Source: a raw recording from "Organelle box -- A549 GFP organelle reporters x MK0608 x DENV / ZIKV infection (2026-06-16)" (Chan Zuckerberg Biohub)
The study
Live A549 human lung adenocarcinoma cells carry one GFP organelle marker and one mCherry virus reporter, and are filmed with or without dengue or Zika virus, in the replication inhibitor MK-0608 or its solvent DMSO.

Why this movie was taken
It is one of 16 fields of well C5 (Zika virus, DMSO), part of a systematic collection and not chosen for its content. Companion wells with this marker are uninfected with DMSO, uninfected with MK-0608, and Zika with MK-0608. Top left: GFP-TOMM20 (mitochondrial outer membrane), maximum projection that may miss part of the cell depth. Top right: label-free phase, one plane. Bottom left: mCherry pAL17, a Zika translocation sensor; from general knowledge, not the record, such sensors are anchored in the endoplasmic reticulum and enter the nucleus once cut by the viral protease. Bottom right: merge, GFP green, mCherry magenta. Spinning-disk confocal, 0.353 µm per pixel, four frames at 0, 6, 12 and 18 h after the first; filming began a few hours after virus addition, dose not given. Gamma 0.7, fixed contrast; bright parts can saturate. No bleaching, drift or focus correction. Cells can move, divide or detach unseen between frames.

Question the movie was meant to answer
Do the sensor's location, the mitochondria and the cells change over 18 h of Zika exposure without the drug, and how?

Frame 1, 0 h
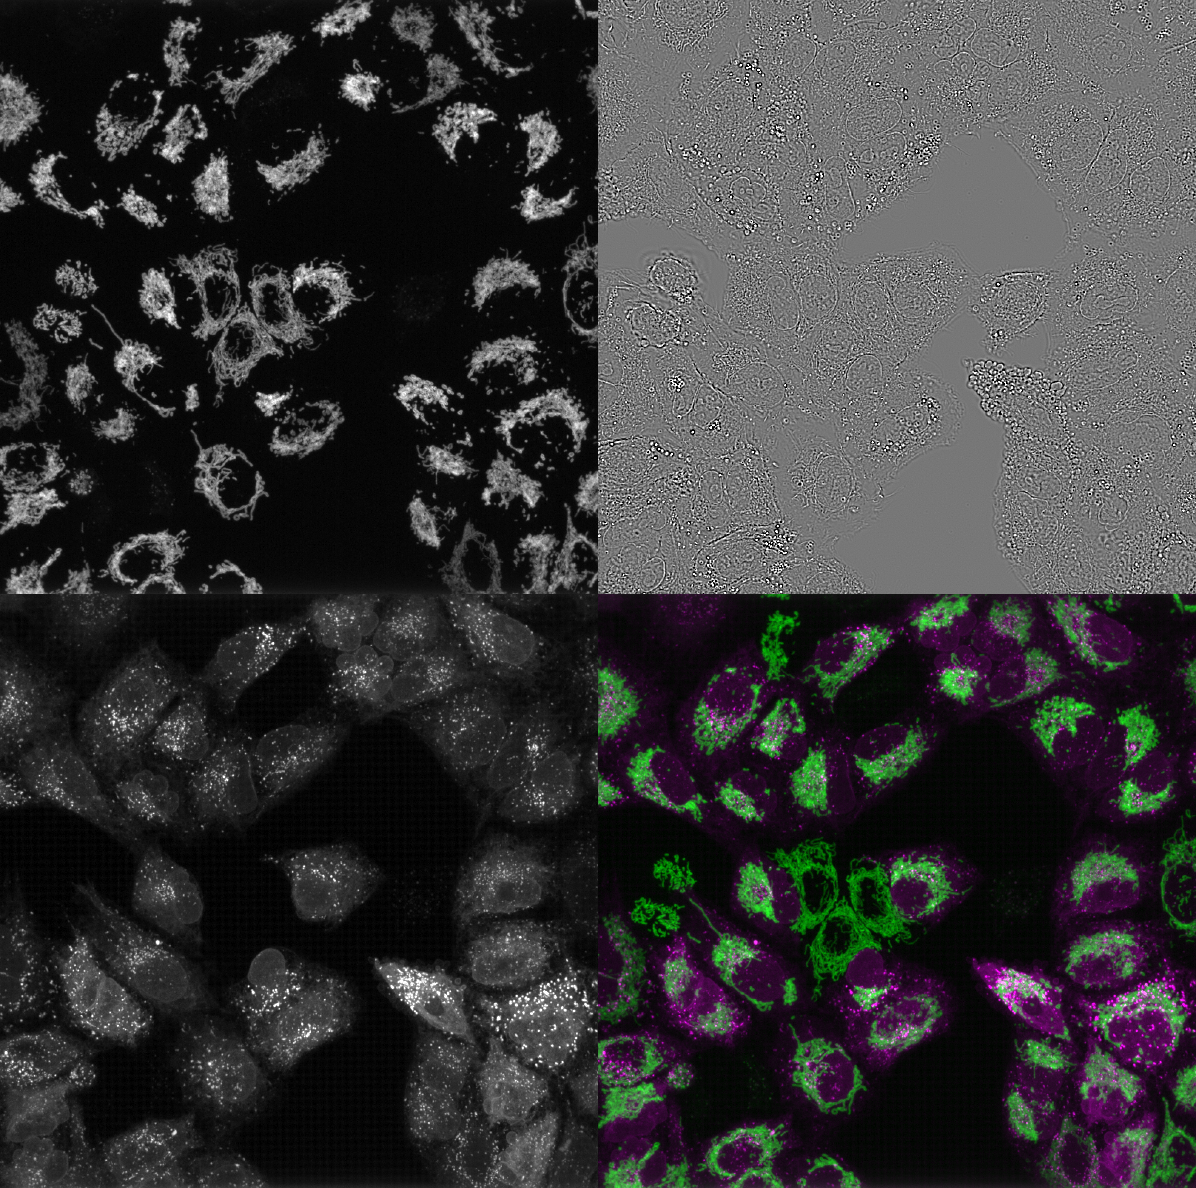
These A549 lung epithelial cells carry two reporters: TOMM20 in the mitochondrial outer membrane, and a Zika sensor thought to be tethered to the ER. Zika builds its replication sites on ER membranes, where its NS2B-NS3 protease cuts the viral polyprotein; the same cut should release the sensor's mCherry into the nucleus. With only DMSO present, replication is unrestrained, so the movie can test whether protease activity appears and whether mitochondria and cell survival change with it.

A few hours after virus addition, most cells look early or uninfected. They are spread in patches with open gaps, and their mitochondria form tubular networks around or beside the nucleus. The sensor lies in the cytoplasm with many puncta, probably aggregates or lysosomal material. Nuclei show a smooth, modest signal, at most about 1.6 times the cytoplasm, as in uninfected companion cells, so cleavage is not evident. Several nuclei are already lobed, some like flowers, with mitochondria and puncta gathered against the lobes. Uninfected companion cells have such nuclei too, so lobing is partly a trait of this cell line.

The cells are not uniform. A trio with fine, long mitochondria has almost no sensor, so cannot report infection. One strongly sensor-positive cell beside a gap is crowded with refractile beads and has short, fragmented mitochondria, suggesting stress, though uninfected wells also hold bead-crowded cells. Two neighbouring rounded cells hold clumped mitochondria, possibly from recent division or loosening attachment.

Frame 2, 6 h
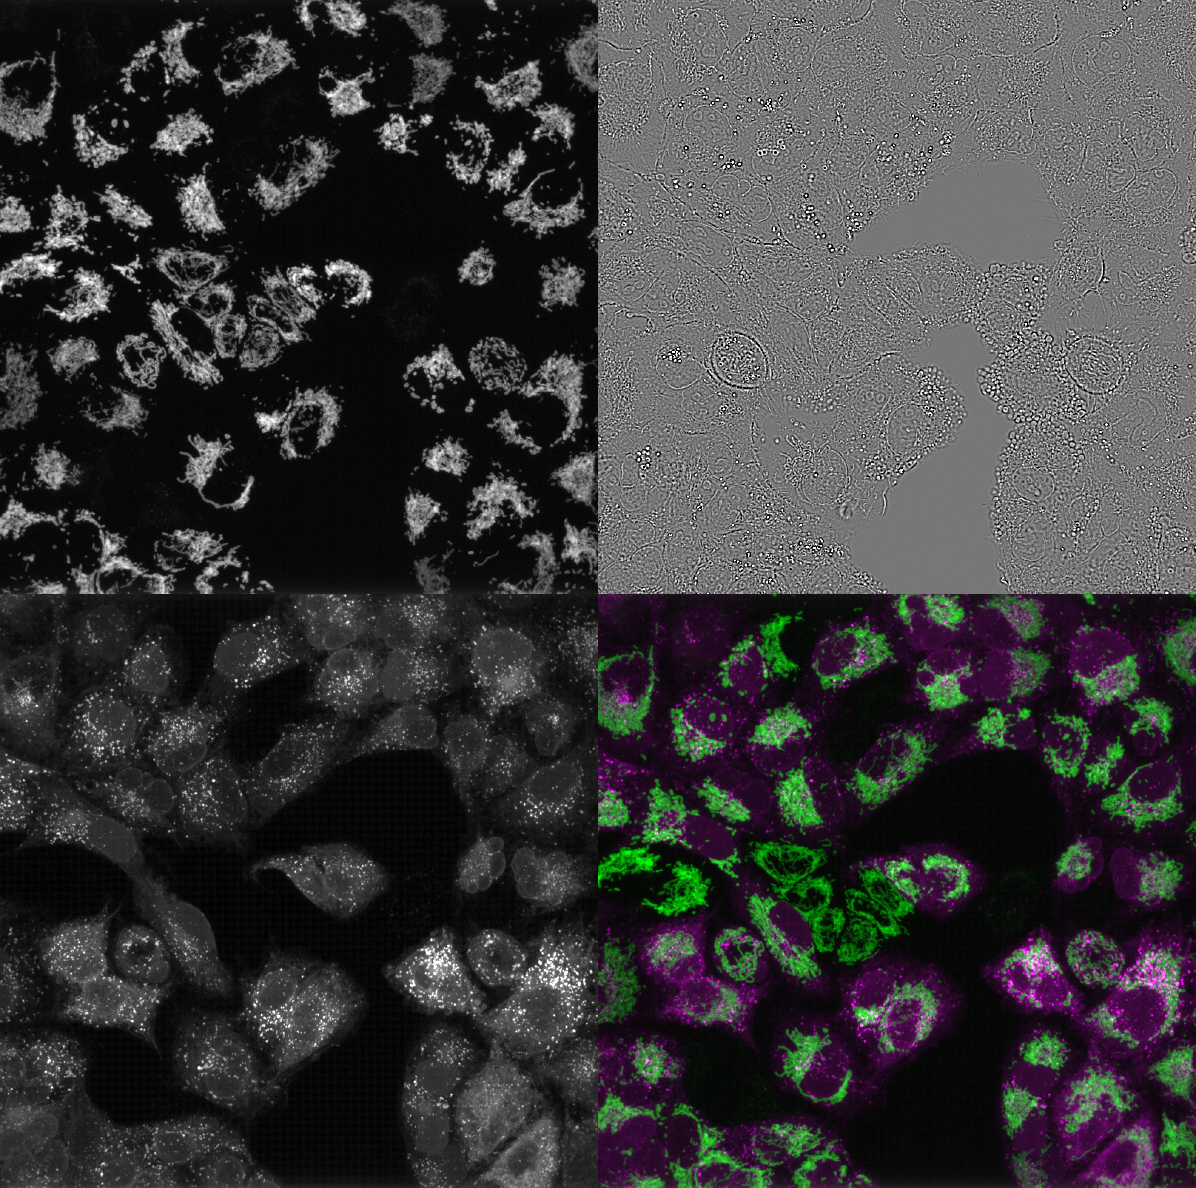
The cells keep proliferating, with still no clear sign of the protease releasing the sensor. The sensor-negative trio now occupies about the same patch as five or six smaller cells with compact networks, so its members probably divided. The sensor-positive cell beside them, at the gap, now holds two mitochondrial masses split by a cleft, probably two daughters. Its long tubules have become short, thick pieces before any sensor release. The two rounded neighbours have flattened and spread their mitochondria, which favours recent division over detachment. Two other cells have rounded, with mitochondria scattered through them, probably in mitosis.

Across the gap, two cells with strongly lobed nuclei lie where one cell with a single, smoother nucleus lay before, so a faulty division may have shaped them. Sensor puncta persist and no nucleus stands clearly above the range seen in uninfected companion cells, so Zika protease activity is either absent or below detection.

Refractile beads now crowd several cells bordering the gap, including one with almost none of either reporter. Faint rings of sensor outline some beads at the cell rim, so they may be surface blebs as much as internal vesicles. In the bead-crowded, sensor-rich cell, mitochondria have gone from short pieces to separate rounded or ring-like bodies, suggesting swelling or fission. Zika can cause ER-derived vacuoles in other cells (PMC6971992), but uninfected wells show similar beads, so edge stress or stored lipid is at least as likely.

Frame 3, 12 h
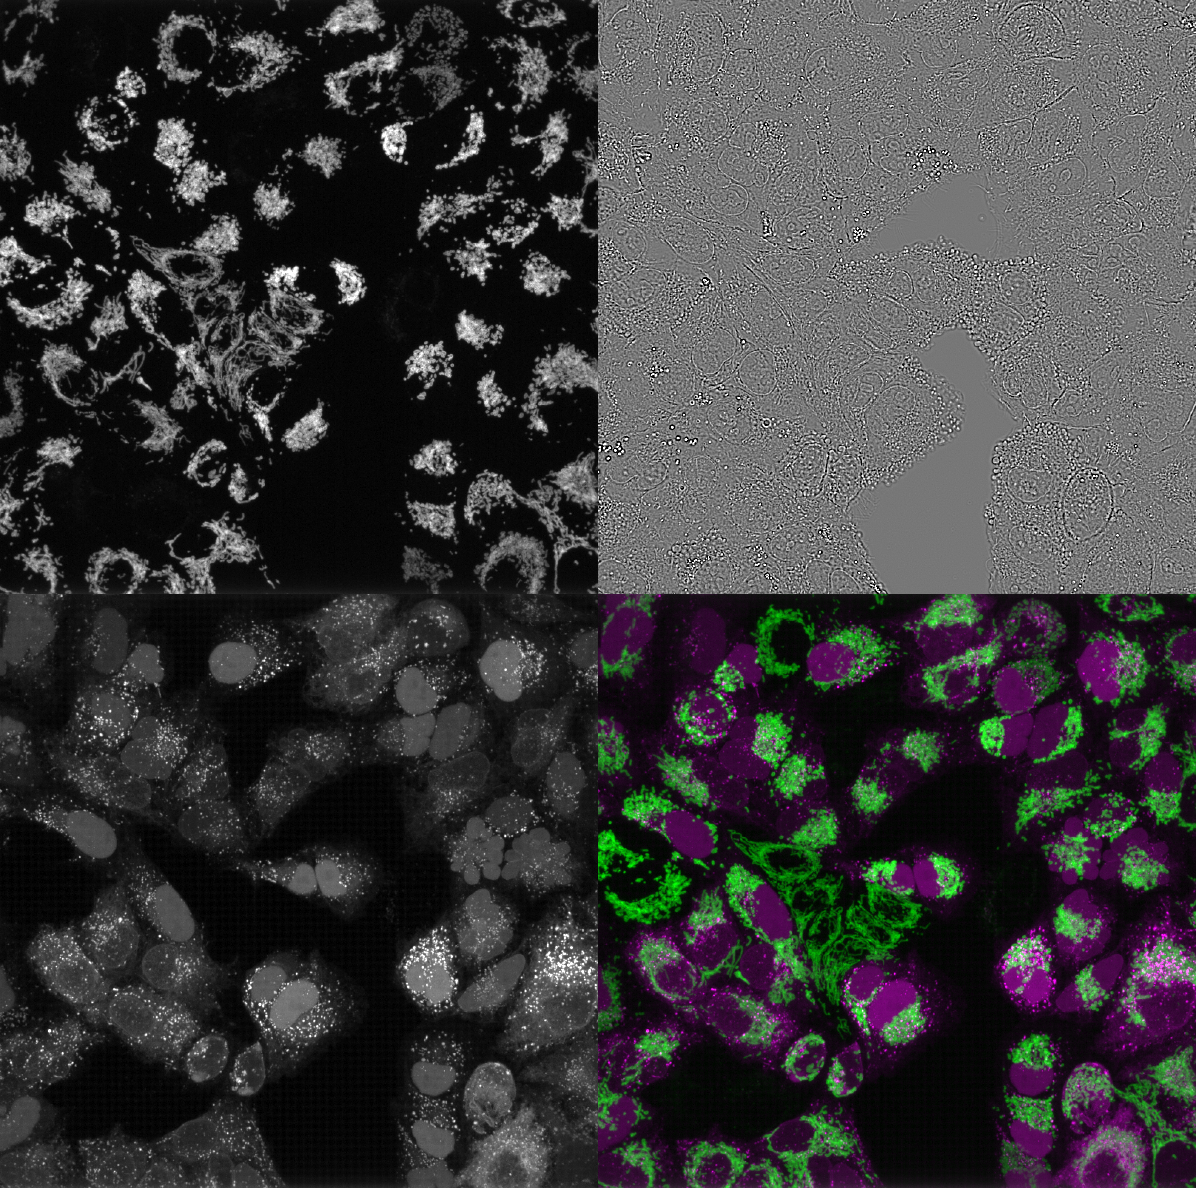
Zika's protease now appears active in many cells. In a large minority, sensor mCherry fills the nucleus smoothly and outshines the cytoplasm, roughly twofold in those cleanly separable, while puncta remain outside it. This fits cleavage freeing mCherry from the ER, after enough viral protein has built up. Neighbours with dark or equally bright nuclei suggest that infection is asynchronous, or still below detection.

Mitochondria are short in several of these cells. In the pair beside the gap, already fragmented before release, they are packed into two compact clumps of short, rounded pieces, consistent with fission or lost fusion. Some sensor-low cells also have short mitochondria, so the link is not exclusive. The sensor-negative group keeps long tubules, but its infection status is unknown.

The bead-crowded, ring-mitochondria cell now has nuclear sensor, making infection likely, although its stress came first. The two lobed nuclei across the gap have filled with sensor, which makes lobes that were already there stand out. Beside them, where a rounded cell stood, lie a lobed nucleus and an elongated one, probably daughters; abnormal division could produce such lobes.

Cells still round up: one near the lower gap holds scattered mitochondria, and two small rounded neighbours look newly divided. Widespread detachment is not evident. The upper gap has shrunk to under a third of its 6 h area, while the lower gap has not closed.

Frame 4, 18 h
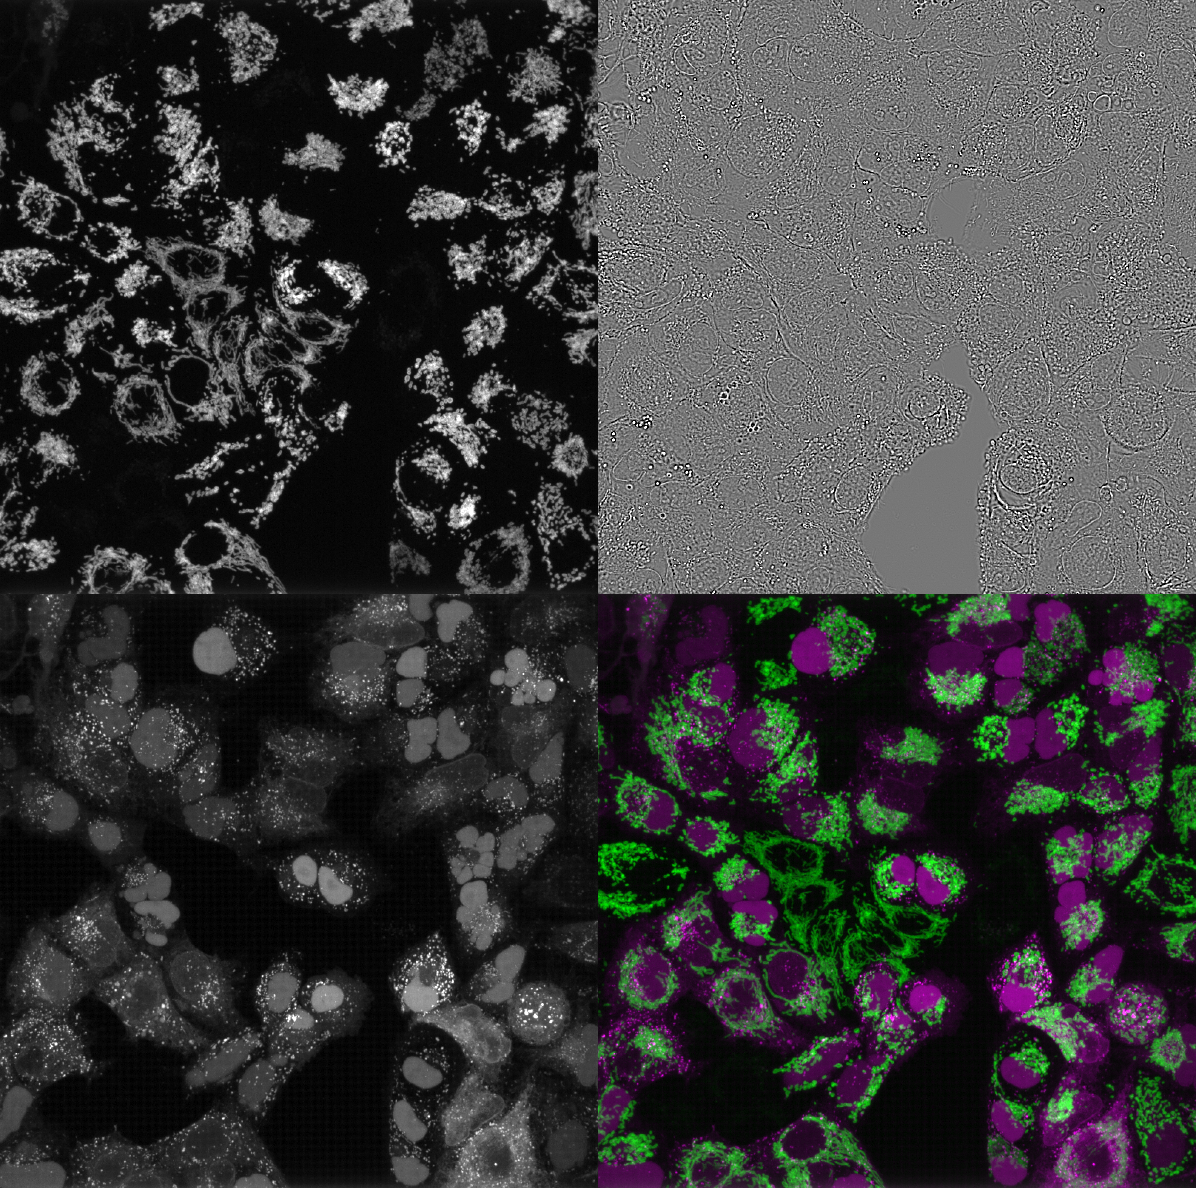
Zika's protease activity appears to persist and reach more cells: more nuclei now hold smooth sensor mCherry brighter than their cytoplasm. Among those cleanly separable, the count rises from seven to seventeen, and the contrast from about 2.1 to 2.7 times the cytoplasm. Release remains uneven, since some strongly sensor-positive cells still have dark nuclei, with mitochondria spread around them.

Many sensor-filled nuclei are indented or lobed, in several separate places, with mitochondria nestled against them. Lobed nuclei were present from the first frame, and filled nuclei show their outline better, so a true increase is uncertain. In Zika-infected liver cells, actin, tubulin and vimentin gather around the nucleus (PMC10766649), which might deform it; abnormal mitosis remains possible.

Mitochondria are more broken up across the field than at the start. In the pair beside the gap, compact clumps have loosened into separate rounded pieces, so collapse is not a fixed endpoint. The sensor-negative group keeps long tubules. Beside the lower gap, a rounded body with its own nucleus, mitochondria and puncta sits within an arc of another cell's mitochondria, probably one cell inside or on top of its neighbour.

Bead crowding has not clearly spread. The ring-mitochondria cell remains attached, two small rounded cells have apparently spread, and another cell has rounded with scattered mitochondria, probably in mitosis. The gaps now cover about a third of their initial area without mass detachment, so cell remodelling precedes any widespread death here.

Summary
Zika builds replication sites on ER membranes, where its protease processes the viral polyprotein. The sensor, thought to be ER-tethered, should release mCherry into the nucleus when that protease cuts it. At 0 h and 6 h the sensor was mainly cytoplasmic and punctate, with nuclei only modestly labelled, as in uninfected wells. The cells were still dividing: a sensor-negative trio became five or six smaller cells by 6 h, and mitotic-looking rounded cells appeared up to 18 h. Refractile beads crowded cells along the gap by 6 h, before clear sensor release. By 12 h many nuclei held smooth mCherry brighter than their cytoplasm, and by 18 h more did, consistent with asynchronous infection reaching detectable protease activity. Several of these cells carried compact clumps or short, rounded mitochondria, while the sensor-negative group kept long tubules. Lobed nuclei were present from 0 h and stood out once filled with sensor. The gaps shrank to about a third of their area as cells spread or multiplied, and no mass detachment occurred, so remodelling came before any widespread death.

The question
Largely answered for the sensor, partly for the rest. Among cleanly separable nuclei, none clearly outshone its cytoplasm at 0 h or 6 h, seven did at 12 h and seventeen at 18 h. The same measure found none in single uninfected fields with DMSO or MK-0608 (the DMSO field lacks 6 h). In two Zika fields with MK-0608 it found none until 18 h, when release appeared in some cells. The release is therefore infection-linked, and fits delay rather than abolition by the drug. Mitochondria broke into more separate pieces, about 27% more per mitochondrial area by 18 h and about 32% more in another field of this well. The change was 12% up and 1% down in the uninfected fields, and 18% and 6% up with virus and drug. This supports modest virus-linked fragmentation, as reported in Zika-infected neural cells (PMC7785723). The cell-by-cell link is incomplete: the pair beside the gap and the ring-mitochondria cell fragmented before their nuclei filled, and some sensor-low cells also have short mitochondria. Gap closure also occurs in uninfected wells. Few fields, which within a well are not independent, and six-hour gaps limit cause and timing.

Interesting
First, lobed nuclei exist at 0 h here and in uninfected cells, so they are not by themselves a sign of infection. One pair with lobed nuclei replaced a single smoother-looking nucleus by 6 h, before release, so division may fail. Whether Zika adds more is unresolved: perinuclear cytoskeleton could press on nuclei, and mitotic defects are reported in Zika-infected neural progenitors (PMC5180086). Label DNA, lamin and viral double-stranded RNA, film every few minutes, and compare with uninfected cells.

Second, some strongly sensor-positive cells, notably at the lower right, keep dark nuclei and spread mitochondria at 18 h. They may be uninfected, resistant or early in infection; low sensor expression is unlikely. Confidence is moderate. Stain for viral RNA and NS3 after filming, and follow them longer.

Third, refractile beads crowded gap-edge cells at 6 h, before clear sensor release, and did not clearly keep spreading. Uninfected wells show bead-crowded cells too, and faint sensor rings outline some beads at the rim, so surface blebs, lipid droplets or an edge response are likelier than Zika vacuoles; focus affects their contrast. Use membrane, lipid and endolysosomal dyes, with uninfected edges as controls.

